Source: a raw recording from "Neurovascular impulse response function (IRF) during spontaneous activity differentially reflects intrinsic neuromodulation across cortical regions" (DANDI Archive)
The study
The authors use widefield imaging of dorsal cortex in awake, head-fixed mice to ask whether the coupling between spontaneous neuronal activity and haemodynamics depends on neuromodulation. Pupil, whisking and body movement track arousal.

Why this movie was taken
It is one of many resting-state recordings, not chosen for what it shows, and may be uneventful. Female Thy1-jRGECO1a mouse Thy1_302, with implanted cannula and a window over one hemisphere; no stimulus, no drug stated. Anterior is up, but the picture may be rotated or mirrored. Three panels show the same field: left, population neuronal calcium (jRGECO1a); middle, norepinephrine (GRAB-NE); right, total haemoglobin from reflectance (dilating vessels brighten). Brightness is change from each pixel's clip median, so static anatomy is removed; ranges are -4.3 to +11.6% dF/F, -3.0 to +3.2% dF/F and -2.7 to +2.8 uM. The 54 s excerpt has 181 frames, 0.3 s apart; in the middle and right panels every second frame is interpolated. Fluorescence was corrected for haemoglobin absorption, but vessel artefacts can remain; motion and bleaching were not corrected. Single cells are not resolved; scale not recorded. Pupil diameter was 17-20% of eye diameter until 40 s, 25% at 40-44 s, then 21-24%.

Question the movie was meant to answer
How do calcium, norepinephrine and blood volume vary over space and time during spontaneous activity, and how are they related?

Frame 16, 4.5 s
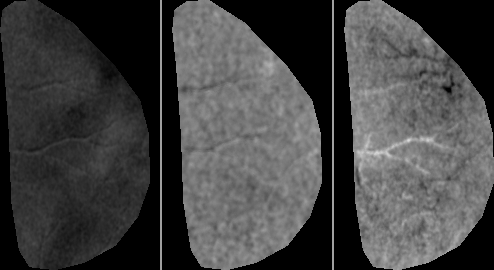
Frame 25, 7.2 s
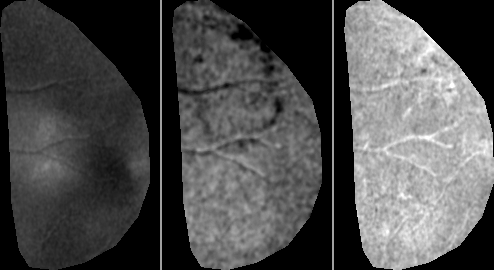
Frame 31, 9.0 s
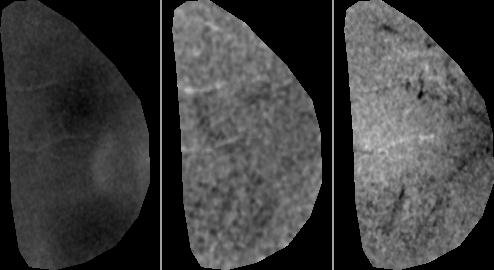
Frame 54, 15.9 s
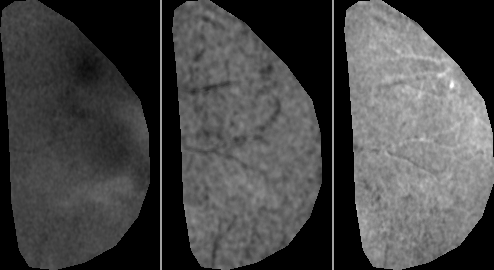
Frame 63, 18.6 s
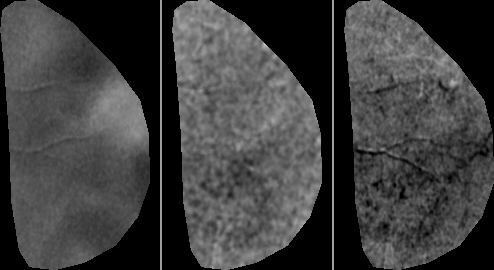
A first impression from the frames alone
The site that bursts most strongly is also a recurrent, compact pocket of silence. Seen: a small spot of unusually low calcium returns at nearly the same anterocentral place at about 4.5, 6.0, 9.0, 19.8, 26.4, 30.6 and 31.8 s, often with sharper edges than the surrounding quiet. By eye it overlaps the anterior medial focus that fires at 35.4, 38.4, 39.9-40.2 and 45.0 s. The notes described a silent central zone and a medial burst but never linked them. The posterior partner shows no equally clear dips. Inference: this population may switch between local down and burst states more deeply than its neighbours, so its silence may help set up the later burst (recovery from adaptation, or release from strong local inhibition). A dull alternative is higher indicator expression or a sharper focal plane there, which would enlarge both excursions.

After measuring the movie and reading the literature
Cortical dark spot: part baseline, part ordinary variability
A patch of mouse cortex that flares late in the clip does dim locally before it, but subtracting a whole-clip median roughly doubled how often it looked unusually dark, and the dimming that remains is no deeper than expected for such a variable site.

Tests that could not be run or came out against come first. The full recording, raw fluorescence and laminar units are not available, so expression cannot be separated from activity. Bimodality by BIC and rebound came out against the proposed mechanism. A pure baseline artefact, my first reading, came out too strong.

The first reader saw a compact pocket of low calcium returning seven times where the anterior medial focus later bursts. On the screen this is correct: the site is among the locally darkest 1.6% of cortex in 7 of 7 frames, and dip and burst centroids overlap.

The excerpt and its normalisation contribute. Each pixel has its 54 s median subtracted, and this site becomes strongly active after 35 s. The median of the early period therefore contains a dark spot, deepest in the mask, within 3 px of the site. With the early period as its own baseline, 5 of 7 frames leave the darkest 5%, and darkest-3% frames fall from 42 to 20 of 118. Late activity alone does not suffice: grafted on control sites it gave too small an offset unless their variance was doubled too.

About half of the dark frames remain, well above the mask mean of 3.5. A test that uses no baseline finds 16 of 118 unusual local drops, and as many local rises. The site thus dims and brightens more than most. Once scaled, its troughs rank 40% in the whole mask as displayed, and 61% or 49% among other high-variance pixels after rebaselining. This is the refutation that the reader named. Its posterior partner does have shallower troughs, also scaled, as the reader said.

The step to down and burst states is not supported. Ten of 11 troughs last one 0.3 s sample, one Gaussian suffices, trough depth does not predict the next peak, and low values came before 4 of 7 events. A negative residual skew (rank 2%) and a two-peaked density estimate point the other way, weakly.

Repetition is unsettled: 2 and 4 of 181 frames at the exact registered pixel in two same-mouse movies, but up to 20 and 21 within 8 px.

What is seen is a highly variable site in one mouse and one clip, its dark side exaggerated by the baseline. The cause of its variability is untested. Regional variance at rest is known (PMC10592480), and so is dependence on baseline choice (PMC8032960). The source paper itself could not be opened; its abstract does not mention the site. Interest is low, mostly as a caution about median-subtracted excerpts.

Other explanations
1) Switching between a local down state and bursts: about 5%. For: 20 of 118 frames still locally dark, clustered at 29.4-31.8 s; residual after global regression has skew -0.32 (rank 2%) and min/SD -3.2 (rank 10%); a density estimate gave two modes. Against: BIC prefers one component (-1.3, while other sites gave +20.9 and +74); 10 of 11 troughs last one 0.3 s sample; scaled depth ordinary. 
2) Silence sets up the burst: about 2%. Low values came in the 1.8 s before 4 of 7 events (13.5, 25.5, 35.4, 37.8 s), not before 39.6-39.9, 45.0 or 46.5 s; depth does not predict the next peak (r 0.14, surrogate mean 0.22, p 0.29, 33 troughs). 
3) Higher expression or sharper focus (the reader's dull alternative): about 40% as a contributor to the high variance, not exclusive of the main account; untestable without raw F0. 
4) Haemoglobin or vessel artefact: about 3%. NE and HbT ranks at the dips are mostly 20-84%, but frame 107, the best dip, has 9.7% and 5.1%, so a small share there is not excluded. 
5) Display clipping: 32% and 29% of site pixels are clipped in frames 21 and 107; it shortens dips rather than making them.

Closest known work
Nearest: PMC10592480 (opened, passages): widefield neuronal calcium in awake mice shows region-specific, strong fluctuations during quiet rest, mapped as regional SD. Same: site-dependent variance at rest. Differs: stresses anterior lateral frontal, lateral somatosensory and visual cortex, and no dips of this medial site are described in the passages read. What is left as new is only this site in one mouse and one clip. 
PMC8032960 (opened, passages): choice of F0 strongly changes the interpretation of calcium imaging. Same: events that depend on baseline. Differs: other preparation; does not treat a whole-clip median in the passages read. 
PMC4686423 (opened, passages): induces local slow waves with OFF periods of hundreds of milliseconds in awake mice, and cites local OFF periods in low vigilance. Same: local silence exists. Differs: spikes and LFP, absent here. 
PMC12632314 (not opened; abstract): induced local ON/OFF periods in awake mice.

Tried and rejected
Rejected: my first reading that the spot is mainly an artefact with only two surviving dips; a check left 20 of 118 locally dark frames. Rejected: my first statement that the dip is absent from the other same-mouse movies; the 8 px tolerance test leaves it open. Tried: SD and MAD scaling; local contrast; global-signal regression; alternative baselines; baseline-free drop; matched high-SD pixels; graft of late activity; injected dips (-2.5%, found in 77-97% of frames against 0-7% before); dip-centre density (9 at the site, mask median 1, 95th percentile 14, maximum 30 at the anterolateral site; dip and bright densities correlate at 0.72); bimodality; rebound surrogates; burst-against-trough maps (r -0.25 to +0.07); NE and HbT panels. Not possible: raw F0, the full 10-minute recording, laminar or interneuron recordings.

